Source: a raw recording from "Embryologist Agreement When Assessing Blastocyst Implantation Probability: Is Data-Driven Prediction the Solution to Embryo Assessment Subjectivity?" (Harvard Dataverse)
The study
Embryologists and a computer model graded videos of human IVF embryos for probability of implantation, and three embryologists also gave morphology scores. The collection was made to examine how such assessments compare. There are no treatment or control groups; this embryo's grades and outcome are not given.

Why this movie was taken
It is one recording of many, not chosen for what it shows, and may be uneventful. One living human embryo lies in a round microwell of a time-lapse incubator (EmbryoScope-type, inferred). Grey is label-free transmitted light at one focal plane, with no fluorescent marker; the large ring is the well wall. There are 467 frames, about 15 min apart (slightly uneven), from 1.3 h to 117.8 h on the instrument's clock (zero inferred to be insemination); frame 100 = 26.1 h, 200 = 51.1 h, 300 = 76.1 h, 400 = 101.1 h. Pixel size, insemination method and culture conditions are unknown; no stimulus or treatment is recorded. The movie comes from compressed video, shrunk, with fixed contrast and no registration; corner labels are blanked and a final embryo-free stretch is cut. Abrupt whole-field changes of position, focus or brightness are probably from the instrument or dish handling.

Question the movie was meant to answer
What visible changes does this embryo undergo during culture, and when, that an observer could use to assess it?

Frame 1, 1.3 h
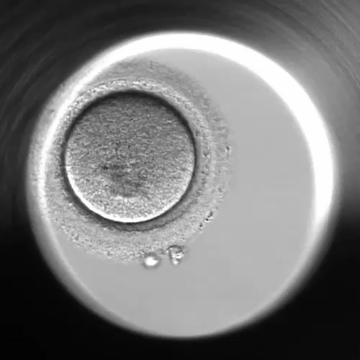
The system is a human egg about an hour after its presumed insemination, still a single large cell inside the zona pellucida, the glycoprotein coat that sperm must bind and cross and that later holds the dividing cells together. In human eggs generally, sperm entry triggers calcium oscillations that release cortical granules, harden the zona and drive meiosis to completion with extrusion of a second polar body. Two pronuclei then form, meet and break down before first cleavage, usually around a day after insemination. Early divisions split the cytoplasm without growth and run largely on maternal RNA and protein until the embryonic genome takes over around the four- to eight-cell stage; compaction and a fluid-filled blastocyst should follow. The recording tests which of these steps this embryo reaches, when, and how evenly.

At present the cell is round and undivided, with finely granular cytoplasm, and it nearly fills its thick, textured zona, leaving little perivitelline space. No pronuclei are visible, as expected this early, so fertilization cannot yet be confirmed. I cannot identify a polar body in this focal plane. A faint darker patch off-centre may be clustered organelles. Two small bodies on the zona's outer surface are probably leftover cumulus cells.

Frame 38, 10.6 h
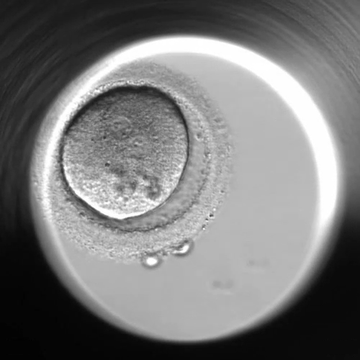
The egg has drawn back from its zona on one side while remaining a single cell, so its cortex has been remodelled without any division. A crescent of perivitelline space opened between about 2.8 and 4.3 h and persists, widest on the side facing the well's centre. The cell, nearly circular at first, is now slightly uneven in outline, and its surface was briefly puckered near 5.8 h. In activated human eggs, cortical granule release and actomyosin contraction around second polar body extrusion produce such changes, so the timing fits activation. However, I see no definite polar body, and fluid loss or position could contribute.

The dark patch has sharpened into separate clumps that stay near one pole, probably clustered organelles or inclusions, not pronuclei. A faint rounded outline now lies in the cytoplasm away from them. It could be an early pronucleus, but one indistinct contour cannot confirm fertilization; two clear pronuclei would.

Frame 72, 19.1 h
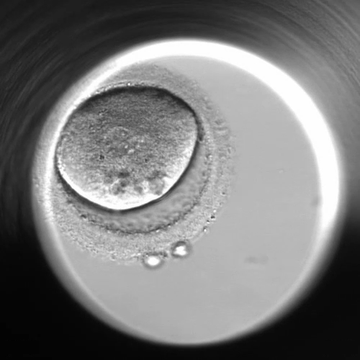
The egg now looks fertilized: it is a one-cell zygote whose two pronuclei have probably formed, come together and moved inward. The faint outline noted at 10.6 h was probably the first of them. From about 11 h a second rounded area containing small bright bodies lies nearer the dark clumps, and by about 12.6 h the two nearly touch. They then stay paired for hours while the first one shifts deeper, so that by 16 to 19 h both lie against each other near the cell's middle. The bright bodies are probably nucleolar precursor bodies, and from about 17 h several gather near the shared border. In human zygotes generally, microtubules and dynein bring the pronuclei together, and chromatin and nucleoli cluster at their interface before breakdown. The contours are low in contrast, so an extra pronucleus outside this focal plane cannot be excluded.

The cortex is also reshaping. The side facing the perivitelline gap flattened around 12 to 15 h, then rounded out again, leaving the cell wider and the gap beneath it larger. The dark clumps stay at their pole, and no cleavage has begun.

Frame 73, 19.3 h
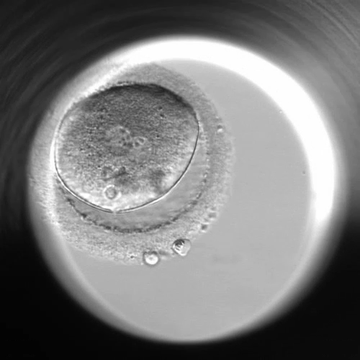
The zygote probably did not change state in these 15 minutes. The focal plane shifted, along with the well's position, so structures that appear new were most likely already there.

The new plane supports the pronuclear reading. Beside a rounded pronuclear outline near the cell's middle, several small round bodies now resolve, some dark and some ring-like, clustered where it meets its neighbour. They are probably nucleolar precursor bodies gathered at the interface, as the bright bodies at 17.6 h suggested; their switch from bright to dark or ringed is optical. Both pronuclei seem to persist, so breakdown has not begun, though the second contour remains faint.

Near the pole with the dark clumps, a sharply bounded round body now appears within the cell's outline. It may be a small vacuole or inclusion, or a polar body lying above or below the cortex; one plane cannot separate these. The cortex is smooth apart from a tiny notch nearby, with no furrow.

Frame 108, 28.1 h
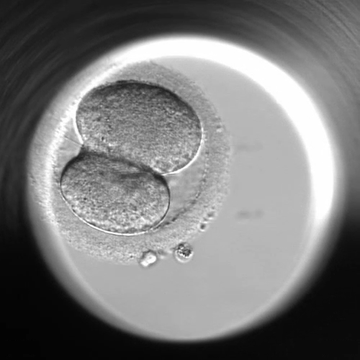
The zygote completed its first mitosis and is now a two-cell embryo. The pronuclear reading strengthened: by 22 to 24 h one pronucleus was sharply bounded, with several nucleolar precursor bodies, beside a fainter second one. Both contours blurred at 25.1 h and were gone by 25.3 h, when the cell had also rounded up and its cytoplasm looked even. Envelope breakdown and cortical stiffening therefore came together, and microtubules probably aligned and separated the parental chromosomes over the next 2.5 h.

Between 27.8 and 28.1 h an actomyosin ring presumably pinched the cell through. The daughter nearer the dark-clump pole looks smaller in this plane, suggesting a somewhat unequal split. No clear fragments or daughter nuclei are visible. Fine strands link the furrow to the zona, probably stretched membrane.

The round body seen at 19.3 h moved to the notch in the cortex and shrank away there by about 21 h, as a vacuole emptying at the surface would, though drift out of focus could mimic this. From about 24 h a separate, blurred body lay in the perivitelline gap beside the clump pole; it may be a polar body out of focus.

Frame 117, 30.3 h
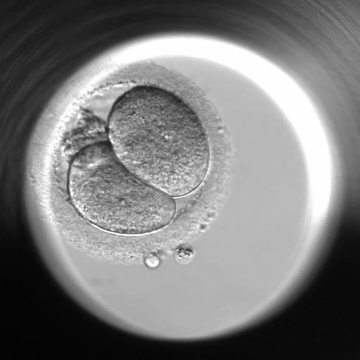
The two-cell embryo is shedding or exposing cytoplasmic fragments beside its fresh cleavage furrow while the daughters settle against each other. Small, irregular bodies first appear there at 28.6 h, on the side where membrane strands ran to the zona, and the cluster enlarges through 30.3 h. Strands still run from the first pieces to the zona, so they may have been tethered as they formed. The location and timing suggest that unstable cortex at the furrow blebbed and pinched off membrane-bound cytoplasm. Some pieces could instead have moved into focus, or include a polar body. Fragmentation is common in human embryos, and its extent is something observers score.

The daughters have also turned and shifted, opening perivitelline space beside the larger one. Their boundary has lengthened into a smooth curve, the smaller cell bending around the larger, as expected when cortical tension relaxes after cytokinesis and adhesion increases. A paler, streaked zone in the smaller cell near the fragments may be organelle-poor cytoplasm or overlapping fragments. Neither cell shows a definite nucleus.

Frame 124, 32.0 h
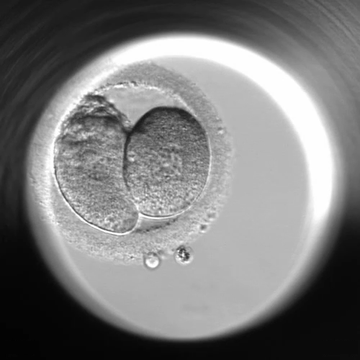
The two-cell embryo is turning as a unit inside its zona, while both blastomeres remain undivided. The zona and its attached outer bodies stay put, so the cells themselves moved, most noticeably between 30.8 and 31.3 h and then more slowly. The cell beside the fragments slid up along the zona as its neighbour swung down, opening perivitelline space above the latter. Relaxing cortical tension, changing adhesion and drag from tethered fragments could drive this; settling could contribute.

The fragments travelled with the turning pair and now cap one blastomere, indicating that they adhere to it. Their overlap obscures that cell's end, so continued shedding cannot be judged. The blastomeres now look similar in area, which weakens my earlier suggestion of an unequal split: rotation through one focal plane may have exaggerated it.

From about 31.5 h, the blastomere away from the fragments shows a faint rounded central area with small bright bodies. This may be a re-formed interphase nucleus with nucleolar precursors, but its boundary is too indistinct to confirm.

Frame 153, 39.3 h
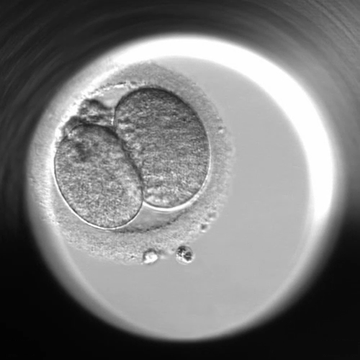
The two-cell embryo has passed through interphase and is probably entering its second round of mitosis, though neither blastomere has cleaved. The nucleus suspected at 32.0 h in the cell away from the fragments is now better supported: from about 33 h it is a rounded area holding several nucleolar precursor bodies, and it stays recognizable to about 37 h. It blurs at 37.0 to 37.3 h and cannot be found by 37.5 h, an abrupt loss consistent with envelope breakdown, although drift out of focus is possible. No definite nucleus resolves in the other cell.

That blastomere swung back up by 33.3 h and closed the perivitelline gap, and the contact flattened, probably through adhesion. From 37.5 h, just as the nucleus is lost, the fragment-capped cell bulges into the contact and a cleft deepens beside the fragments, suggesting mitotic rounding. Its partner is elongated, with streaked cytoplasm that may reflect organelle rearrangement.

The fragments persist without clear growth. With its end now exposed, the capped cell again looks smaller, so the near-equal sizes I saw at 32.0 h were probably misleading.

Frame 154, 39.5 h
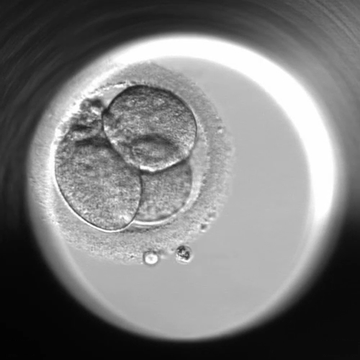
The embryo has become three-celled: the larger blastomere, away from the fragments, completed its second cleavage within about 15 minutes, while the fragment-capped cell remains undivided. The new boundary runs roughly across the parent's long axis, as expected if the spindle had aligned with its elongated shape before an actomyosin ring pinched it through. This strengthens the reading that its nucleus broke down for mitosis at 36 to 38 h, and its elongation at 39.3 h was probably part of late division. The bulging I took as rounding of the capped cell may instead reflect its partner changing shape.

The daughters already overlap in depth and press against the capped cell. The dark-edged oval inside the upper daughter is therefore probably its sister's edge seen through it, not a nucleus, and their relative sizes cannot be judged. The fragments have shifted with the cells, without clear new shedding. A three-cell stage shows the two blastomeres are not in step; how long it lasts will measure that asynchrony.

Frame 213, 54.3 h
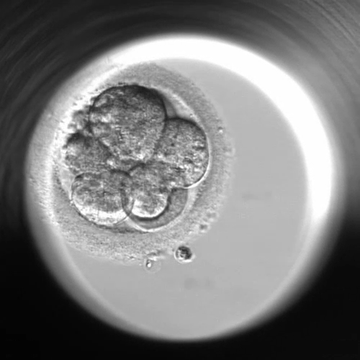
The embryo completed its second round of cleavage, paused, and then entered a third, reaching probably at least seven cells. The fragment-capped blastomere had given way to a smaller sphere by 39.8 h, and its sister's edge showed beside it along the zona by 40.5 h. The three-cell stage therefore probably lasted about 15 minutes, and at most an hour, so the two blastomeres were nearly in step. The four cells then held nearly the same arrangement to 49.3 h, a long interphase in which chromosomes presumably replicated. In human embryos, major genome activation begins around this stage, but nothing here reports transcription.

The third round was spread over about 2 h. By 51.8 h the blastomere farthest from the zona's attached bodies had split, its daughters overlapping in depth; its neighbour facing the well's centre followed by 52.6 h and the inner sphere by 53.8 h. The largest visible cell lies where the first of these pairs formed, so it is probably one daughter with its sister hidden beneath, although a reversed cleavage cannot be excluded. Overlap hides the exact count.

Fragments persist between cells and zona; cell rearrangement now partly obscures them. Deep clefts between rounded cells show that compaction has not begun.

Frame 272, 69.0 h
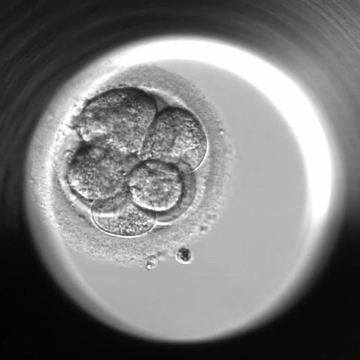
The embryo has settled into another long interphase after its third-round divisions, with cells repositioning rather than clearly multiplying. Most movement came before 56.8 h, when the blastomere nearest the zona's attached bodies slid outward and its inner neighbour rounded into a distinct sphere. The pattern then barely changed through 66.5 h, as expected while cells replicate DNA. Six blastomeres are readily distinguishable, one mostly hidden behind the sphere, and the sister of the largest cell, last seen soon after the 51.8 h division, is probably still beneath its neighbours. The largest cell shows no cleavage here. Overlap still hides the exact count.

By 69.0 h the cell beside the largest one has rounded, with a sharper edge and deeper cleft. This may be mitotic rounding before division, or only reduced adhesion. A new faint line within another cell could be an overlapping neighbour. Fragments along the zona are less visible, perhaps covered or out of plane; resorption cannot be shown. The cells remain individually rounded, so compaction has not begun.

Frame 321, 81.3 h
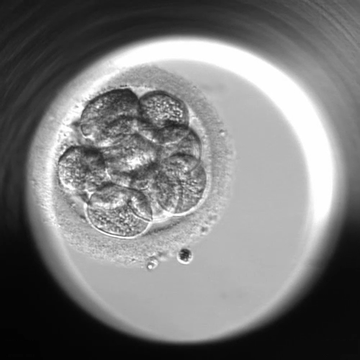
The embryo left its long interphase and began a staggered wave of cleavages, reaching probably ten or more cells by 81.3 h. The largest blastomere divided first, between 72.0 and 72.3 h, into one daughter against the zona and one deeper. If it arose in the 51.8 h division, this was its fourth round after a cycle of about 20 h, though lineage is uncertain. Its neighbour on the side facing the well's centre rounded and enlarged in outline from about 73.5 h, first perhaps by filling space left by the divided cell and then by mitotic cortical stiffening, and was two cells by 77.0 h. New boundaries then appeared near the former sphere, and the large cell opposite it became visibly smaller by 81.3 h, probably by dividing. No neighbour of the largest cell visibly split until after 75 h, so the rounding I noted at 69.0 h was not imminent mitosis.

Debris-like fragments reappeared beside the largest cell's daughters at 73.0 h, so at least some had been hidden, not resorbed. Inner contours now blur, perhaps from early adhesion but also from overlap; outer cells still bulge, so compaction is not established.

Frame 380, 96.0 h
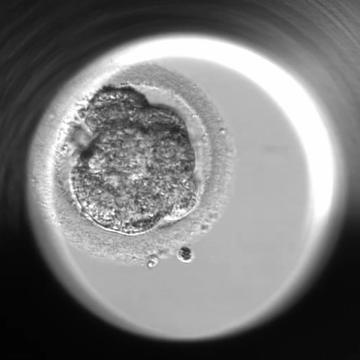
The embryo has compacted into a morula: its blastomeres gave up their rounded shapes and drew together into one mass. Cells near the zona's attached bodies were still rearranging, and probably dividing, through 86.3 h, with crisp outlines, so the blurred inner contours at 81.3 h were overlap, not early adhesion. From 88.8 h those same cells flattened against each other, and by 91.0 h their boundaries had largely disappeared. Compaction then spread toward the opposite side, taking in most of the embryo by 93.5 h. The central sphere joined last: it stayed distinct to about 95 h and was indistinct by 96.0 h.

In human embryos, rising actomyosin tension at cell-medium surfaces, with E-cadherin holding contacts, drives this change, and it fits the smoother outline and newly opened perivitelline space here. Compaction is incomplete: a lobe opposite the attached bodies still bulges behind a notch and may be joining late or being left out. Fragments remain outside the mass in the cleft beside it. No cavity is visible yet.

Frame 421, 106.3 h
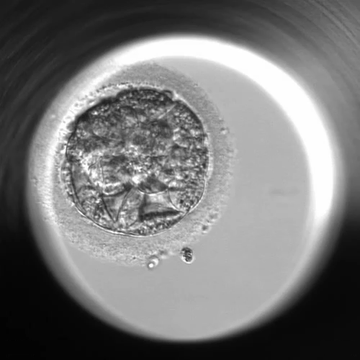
The embryo is becoming a blastocyst: it is pumping fluid into itself and opening a cavity. First, compaction partly reversed. Between 97.0 and 97.8 h cells over the half away from the attached bodies rounded apart, many smaller than before, while the edge nearest those bodies stayed mostly flattened. This suggests a wave of mitosis, though transient loss of adhesion could contribute. The outer cells re-flattened from 99.5 h. A large rounded inner cell, still single then, was replaced by two side by side at about 100 h, probably by division, and by 101.3 h the outline was smooth around that pair. The lobe I thought might be left out at 96.0 h was taken into the mass.

Clear pockets appeared by 104.5 h near the attached bodies, where compaction began, and by 106.3 h were larger, crossed by thin partitions that are probably stretched cells or membranes. In mammalian embryos, outer cells seal with tight junctions and move sodium inward, water follows, and small lumens merge. The embryo has swollen to nearly fill its zona, which is not clearly thinned. An inner cell mass is not yet distinguishable.

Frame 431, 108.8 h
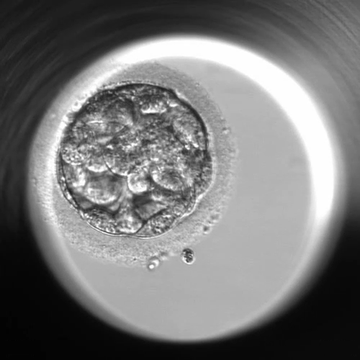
The embryo is still accumulating fluid, but as several scattered pockets, not yet one blastocoel. From about 107.5 h clear spaces and smooth, curved boundaries spread from the pole near the zona's attached bodies into the middle and the opposite side. The first pockets did not simply grow: they narrowed around 107.5 h, then changed shape as rounded profiles pressed into them. These are probably cells being separated by fluid, though some smooth ovals could be lumens themselves. In mouse embryos, pressurized fluid opens contacts and small lumens then drain into larger ones; similar exchange may be occurring here.

The embryo widened modestly and closed most of the remaining perivitelline gap, as expected if outer cells form a reasonably tight seal. Granular, lens-shaped cells now line the zona near the attached bodies, probably early trophectoderm. By 108.0 h a small lobe also bulged outward on the side facing the well's centre, locally indenting the zona; hatching is not shown. No inner cell mass is definite.

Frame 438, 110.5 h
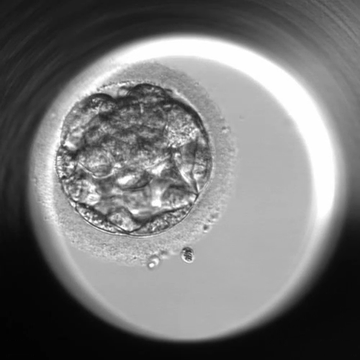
The early blastocyst contracted briefly and then began refilling. Fluid spaces were still opening at 109.3 h, but by 109.8 h the embryo had pulled away from the zona on the side opposite the attached bodies, its pockets had narrowed and its centre had become a dense granular mass. Its outline area fell only about a tenth, so this was a weak contraction rather than the major collapse that clinics usually score as at least half the volume lost or half the trophectoderm detached (PMC10546075). Fluid probably escaped through a brief breach in the outer epithelium, perhaps where a dividing cell loosened its junctions, while actomyosin tension drew the cells inward.

From 110.0 h clear spaces reopened near the attached bodies, and by 110.5 h they were broad and crossed by taut partitions, so sealing and ion-driven pumping evidently resumed quickly. Recovery is incomplete: rounded cells still bulge into the perivitelline gap, beside small bodies that may be fragments. The lens-shaped cells kept lining the zona, strengthening their reading as trophectoderm. The lobe seen at 108.0 h has flattened into the smooth outline, so it was a temporary bulge. The dense mass could include future inner cell mass, but overlying cells prevent confirmation.

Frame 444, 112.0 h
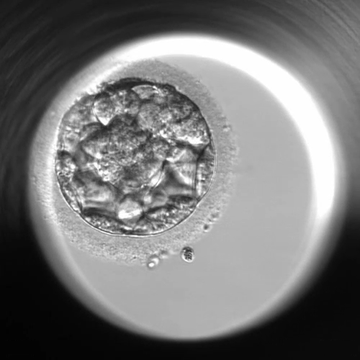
The early blastocyst has recovered from its brief contraction and is expanding again. By about 111.3 h its outer cells had closed the perivitelline gap opposite the attached bodies, and by 112.0 h the embryo is slightly wider than before, so the trophectoderm has evidently resealed and is pumping against the zona.

Fluid spaces near the attached bodies broadened and lost some partitions around 111.0 to 111.5 h, consistent with small lumens merging. Fluid pressure probably bows some boundaries, while tapering bridges still tether the central mass to the wall near 112.0 h. A bright, rounded cell or small lumen also protrudes into the cavity between the lens-shaped trophectoderm cells.

From 111.8 h, the central granular mass stands out as a compact cluster, as spaces and rounded cells separate it from the far wall. This makes it a stronger candidate for inner cell mass, but it could still be trophectoderm seen face-on above or below the cavity.

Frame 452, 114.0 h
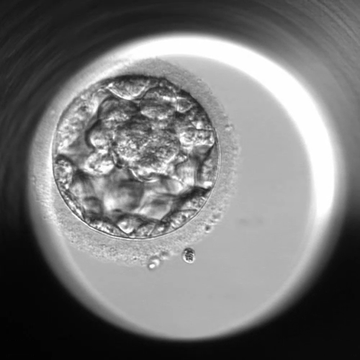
The blastocyst is expanding as its separate fluid spaces increasingly act as one cavity. Its diameter has grown about 5% since 112.0 h, with the perivitelline gap closed throughout, so the trophectoderm is holding its seal while ion transport draws water in. The zona looks slightly narrower in places, probably from early stretching, but it remains thick.

The cavity near the attached bodies widened fastest after 112.3 h. The tapering bridges there had loosened or detached by 112.8 h, and by 113.8 h a broad space crossed most of that side, though faint partitions remain. The bright protruding body sank back toward the wall by 112.8 h, so it was probably a trophectoderm cell flattening under pressure.

The central granular mass drew away from this cavity, and from 112.8 h rounded cells stood out along its edge. By 113.8 h fluid also separated it from the wall on the side away from the well's centre. This strengthens the inner cell mass reading, but some lobes may be trophectoderm or unincorporated cells.

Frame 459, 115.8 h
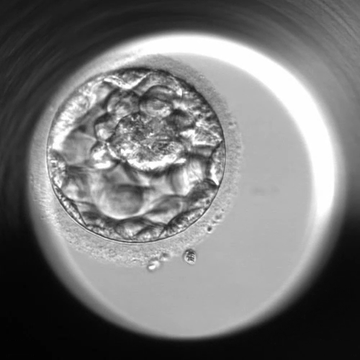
The blastocyst is expanding steadily and its inner cell mass candidate is compacting. Diameter rose about 7% since 114.0 h, roughly a fifth more volume if spherical, with no collapse, so the trophectoderm is sealing well as ion transport draws in water. The zona now looks thinner, especially on the sides facing the well's centre and away from the attached bodies, which supports the earlier hint of stretching.

The central mass was broad and loosely outlined at 114.3 h, but its edge sharpened from 114.5 h and by 115.3 h it was a tight, granular oval with hard-to-resolve cell borders. Stronger adhesion and cortical tension probably drew its cells together, making the inner cell mass reading more convincing, though focus may contribute. Several rounded cells remain distinct around it; they could be late joiners, trophectoderm or excluded cells.

Fluid widened between these cells and the wall. A smooth, blurred dome in the main cavity, clear by 115.3 h, is probably a trophectoderm cell out of plane or a residual lumen.

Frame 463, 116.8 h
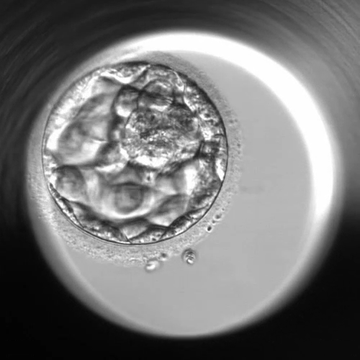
The blastocyst continues to expand while its probable inner cell mass (ICM) settles into a rounder cluster nearer one wall. Diameter grew about 4% in an hour, roughly an eighth more volume if spherical, without collapse, so trophectoderm pumping continues to outpace leakage. The zona remains intact and shows no hatching.

The granular mass kept its tight edge but shifted toward the wall facing the well's centre, mostly after 116.3 h, while fluid widened on its opposite side. Unequal cavity growth and tethering to that wall probably carried it there. A rounded cell on the wall-facing side lost its distinct border by 116.5 h and may have joined the mass, favouring a late joiner over an excluded cell, though overlap could hide it. On the fluid side, rounded cells also became indistinct, but two beneath the wall opposite the attached bodies persist.

The blurred dome in the main cavity narrowed, consistent with a flattening trophectoderm cell or shrinking lumen, though focus could contribute.

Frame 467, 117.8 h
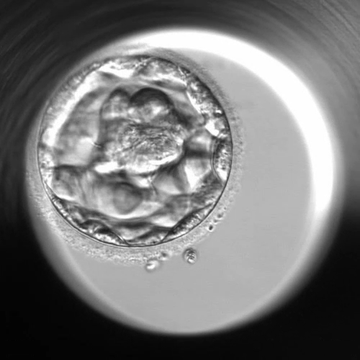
The blastocyst keeps expanding, and its probable ICM is coming away from the trophectoderm on two sides as fluid works in behind it. Diameter grew another 4-5% without collapse, and the zona thinned further but remains unbreached, so the embryo has not hatched by the end of the recording.

Between 117.0 and 117.5 h fluid opened beneath the wall opposite the attached bodies and the mass withdrew from the wall facing the well's centre, leaving a narrow bridge beside a now distinct lens-shaped trophectoderm cell. The shift toward that wall at 116.8 h was therefore temporary, not firm anchoring. Pressure probably peeled weak contacts while tension kept the mass cohesive; attachment above or below this plane cannot be seen.

The two rounded cells moved with the mass and now protrude from it as domes, so they adhere to it more than to the wall. They may be late joiners or poorly integrated cells. Remaining partitions and the blurred dome show that the cavity is still not completely clear.

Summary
A fertilized human egg divides its cytoplasm inside the zona pellucida, then its cells adhere, seal an outer epithelium and pump in fluid. This egg pulled back from its zona by 4.3 h and carried two probable pronuclei that nearly touched by about 12.6 h and whose contours were gone by 25.3 h. Cleavage gave two apparently unequal cells by 28.1 h, with fragments beside the furrow from 28.6 h, then three cells at 39.5 h and four probably by 39.8 h. Further divisions gave probably at least seven cells by 54.3 h and ten or more by 81.3 h, staggered between long interphases. Adhesion and cortical tension probably drove compaction from 88.8 h; cells over one half rounded apart near 97.8 h and the outline was smooth again by 101.3 h. Fluid pockets appeared by 104.5 h. After a weak contraction at 109.8 h, the trophectoderm resealed and the blastocyst widened about a quarter from 110.5 to 117.8 h, roughly doubling its volume if spherical. The zona thinned without hatching, around a compact probable inner cell mass.

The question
The movie answers it partly. An observer could time pronuclear disappearance (25.1-25.3 h), first cleavage (by 28.1 h), the two-cell stage (about 11 h), the very brief three-cell stage (39.5 h to about 39.8 h, at most 40.5 h), the third round (51.8-53.8 h), compaction (88.8-96.0 h), cavitation (by 104.5 h) and expansion (110.5-117.8 h). Frames at 30.3 and 69.0 h show fragments or uneven cells; 110.5 and 117.8 h show incomplete recovery from the contraction, then expansion, thinned zona and the probable inner cell mass. Pronuclear number, polar bodies, exact counts after four cells, fragment volume and inner cell mass identity remain uncertain in one focal plane. Without grades or outcome, the movie cannot show which changes predict implantation.

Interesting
1. Fragments appeared at 28.6 h where strands had linked the new furrow to the zona. Tethered cortex may tear or bleb during cytokinesis. The coincidence is clear, but cause is uncertain, since focus may have revealed existing pieces. Membrane and actin imaging through first cleavage, with DNA stain to exclude polar bodies, would test it.

2. Compaction and the first visible fluid both began near the zona's attached bodies (88.8 and 104.5 h), and that edge also stayed mostly flattened when the other half rounded apart near 97.8 h. Early-compacting cells may seal or pump first. I am moderately sure of the shared location, but cells could have rearranged between these times. Lineage tracing with E-cadherin and ZO-1 imaging, in three dimensions and many embryos, would test the link.

3. Compaction loosened near 97.8 h as smaller cells appeared, and a brief contraction, about a tenth of the outline area, followed at 109.8 h. Mitosis may weaken contacts each time. The shape changes are clear; the mitotic link is likely for the first, speculative for the second. Chromatin and junction reporters, with a permeability tracer, could separate division from leakage or contraction.

